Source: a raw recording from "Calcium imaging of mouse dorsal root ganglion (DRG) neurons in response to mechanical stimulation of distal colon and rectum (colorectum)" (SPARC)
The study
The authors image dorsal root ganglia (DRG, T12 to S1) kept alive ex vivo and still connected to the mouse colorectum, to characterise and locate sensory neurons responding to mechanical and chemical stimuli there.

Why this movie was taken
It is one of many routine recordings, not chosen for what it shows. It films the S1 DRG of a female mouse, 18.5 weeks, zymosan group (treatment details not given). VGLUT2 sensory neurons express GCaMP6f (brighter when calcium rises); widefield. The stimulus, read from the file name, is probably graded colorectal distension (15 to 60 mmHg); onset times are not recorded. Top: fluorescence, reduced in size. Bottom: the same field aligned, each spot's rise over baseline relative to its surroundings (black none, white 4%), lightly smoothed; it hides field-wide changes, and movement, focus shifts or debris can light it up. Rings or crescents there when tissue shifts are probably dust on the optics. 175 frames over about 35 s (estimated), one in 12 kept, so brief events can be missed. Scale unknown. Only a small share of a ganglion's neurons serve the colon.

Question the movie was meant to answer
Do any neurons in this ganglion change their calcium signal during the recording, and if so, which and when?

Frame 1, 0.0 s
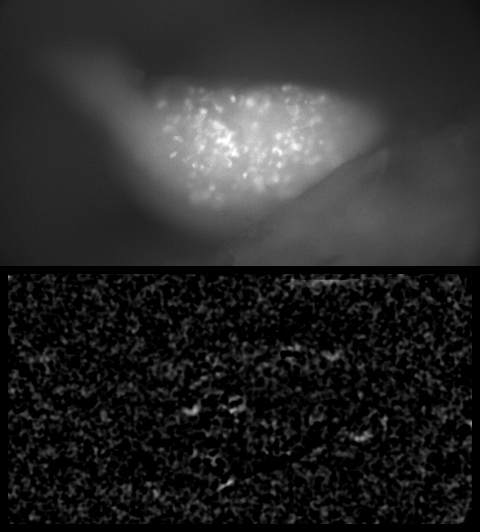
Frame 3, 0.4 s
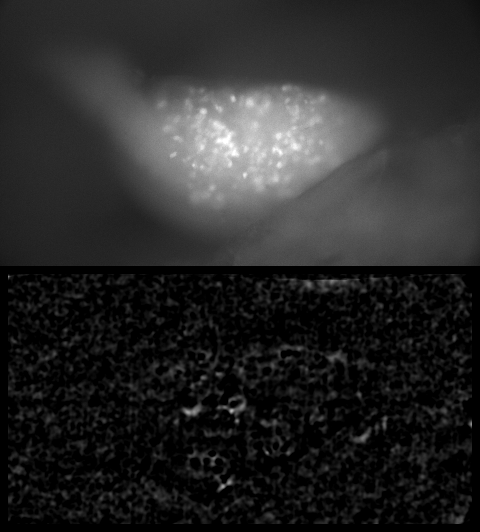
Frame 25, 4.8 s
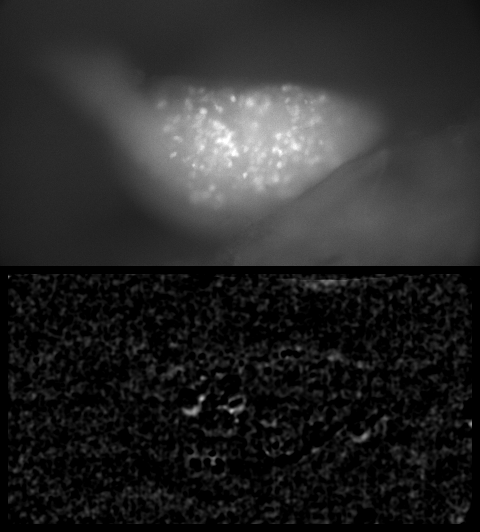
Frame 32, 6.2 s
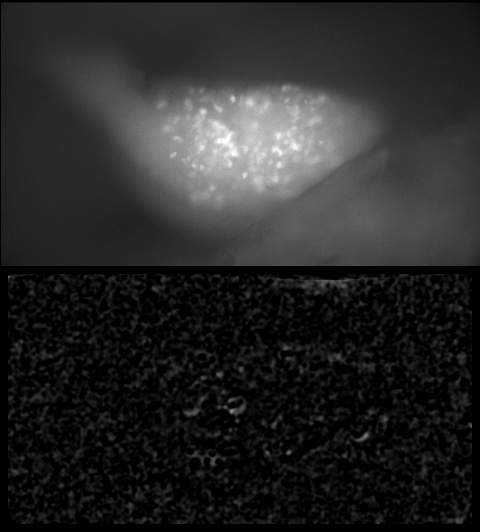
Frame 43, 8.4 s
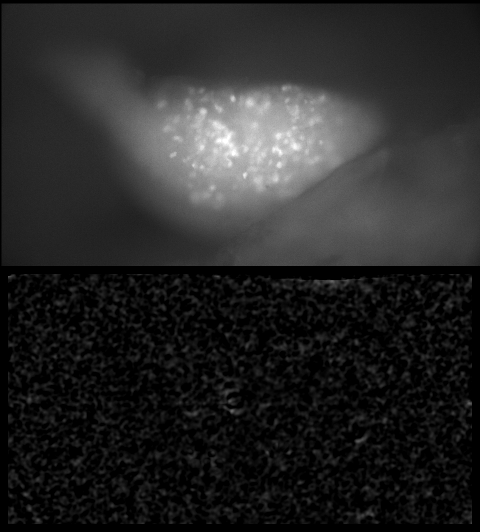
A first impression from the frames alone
One VGLUT2 neuron gives a brief calcium transient before any tissue movement. In the sheets, a compact soma-sized spot stands beside the arc at 4.8 s. It is absent at 3.8 s and gone by 5.8 s, while the arc itself keeps its shape. My notes measured about a 3% rise from 4.2 s and recovery by 5.4 s with the ganglion still. A fast rise and slower fall in one cell, without displacement, is what a short spike burst invading the soma should produce (established knowledge). It precedes the first pull, so it looks like ongoing discharge rather than a distension response (inference). Its colonic identity and any link to zymosan are unknown.

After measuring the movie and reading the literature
One sensory neuron fires before gut stimulation begins
In a living mouse sensory ganglion one nerve cell flashed with calcium for about a second before any visible gut-driven movement, and the same spot flashed again later and once in a second recording, so it is probably a neuron that fires occasionally; why it fires is untested.

First, what cannot be tested here: whether the firing is spontaneous, where it starts, whether the cell serves the colon, and whether zymosan matters. Valve times, colonic labels, nerve block and the full-rate file are all missing. What follows concerns one site in one ganglion, with three clear events.

A ganglion kept alive with its nerve and colon should be mostly quiet before distension. The first reader saw one cell brighten at about 4.8 s. That is really there. A cell-sized spot rises 2.5-3.2% over its surroundings, peaks at 4.6 s and is nearly back by 5.4 s, in the raw fluorescence, while the surrounding ring and the dust arc stay flat. The tissue is still to about a tenth of a pixel. In the still epoch the site reaches +2.23%, while the most extreme other ganglion pixel reaches only +0.90% or -0.93%.

The strongest support is recurrence. The same pixels brighten at 27.3 s (+1.33%) and in the same ganglion's shear recording at frames 74-75 (+1.38%); at each, none of 16,095 other ganglion pixels rises or falls as much. A particle or glitch would not return to the same place. A fourth candidate failed this test. My automatic filter separated the event less well (z 8.1 against a negative tail of 7.0), so I rely on the site tests.

One or two action potentials suffice: the source group's single-spike transients are 1.31 +/- 0.19 s wide at a quarter of peak, against 1.12 s here. But the amplitude is a little low, and a shoulder slows the rise, so the spike reading is about 70% and 'burst' is not needed. Displacements form four periods from 6.2 s, matching the paper's four 5-s steps, so event 1 probably precedes the first step by about 1.5 s. The other two fall within stimulus recordings and do not show spontaneity. The site is not raised in any of four steps, though moving dust weakens that test.

Nothing ties it to inflammation. A similar, slower event precedes movement in one of four other ganglia, from a saline mouse; the one other zymosan ganglion opened shows none above noise.

The paper's text describes evoked responses only, yet the phenomenon is familiar: about 5% of DRG cells fluctuate unstimulated in vivo, and 10% in control mice against 32% after inflammation. What is left as new is this one instance. Its use is as a caution: such transients can contaminate baselines or be mistaken for responses.

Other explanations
1. Drifting particle or dust edge (about 1%). For: beside a dust arc. Against: centre fixed, arc flat, tissue still, recurrence at the same pixels in another recording.
2. Noise, compression, display (under 1%). Against: present in the raw panel over several frames, no identical frames, site unsaturated; no pixel of either sign matches.
3. Focus shift or residual motion (about 1%). Against: annulus flat, bright neighbours unchanged.
4. Response to an unrecorded early stimulus, such as valve opening, residual flow or gut contraction (about 15%). For: onset is inferred; two events fall inside stimulus recordings. Against: no displacement at 4-5 s; in all four steps the site's hold level is slightly below the gaps (-0.24, -0.52, -0.62, -0.29%), not raised or graded. Dust shadows shift during steps, so this is a weak test.
5. Non-spiking calcium release (about 10%). For: shoulder, small size. Against: duration matches evoked single spikes. Not testable at 5 frames/s.
6. Within the main explanation, ectopic discharge from dissection or a cut axon of a non-colonic neuron (about 40%); cannot be separated here.

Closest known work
Nearest opened: PMC5898788 (passages), about 5% of mouse L4 DRG cell bodies (79 of 1616) fluctuate without stimulation, read as ongoing activity, and single spikes detected. Differs: in vivo, GCaMP6s, somatic ganglion.
PMC11017743 (passages): 10.2% of L4 neurons spontaneously active in control mice, 31.5% after CFA. Same phenomenon, already in controls.
PMC7991386 (opened): same preparation and indicator, same transient width; evoked only.
PMC6513768 (passages): same group, L5-S1, single-spike size checked by electrophysiology; evoked.
PMC7811974 (passages): S1/L6 C-nociceptors spontaneously active (mean 0.33 Hz) in TNBS-colitis rats, none in normal rats; rat, in vivo, identified cells.
PMC9948025 (abstract only): ex vivo mouse skin C-fibres about 0.1 Hz in control conditions.
Left as new: only this instance, one S1 site ex vivo in this deposit; no new phenomenon.

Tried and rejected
- First whole-movie search was swamped by dust arcs (main) and the dim surround (shear).
- Double-exponential fit unconstrained.
- Shear frames 143-144 rejected as an event.
- Earlier site ranking by noise-scaled whole-movie maximum was diluted by dust shifts (0.13% of pixels ranked as high in the main movie); replaced by still-epoch and local tests.
- Other shear candidates (162,221; 141,214) not pursued.
- No zymosan-saline comparison: too few ganglia.
- Could processing have made it? The lower panel is aligned, ratioed and time-smoothed, but the event is in the unaligned upper panel. That panel is reduced in size and keeps 1 frame in 12, which limits timing but cannot place a rise at one site three times.

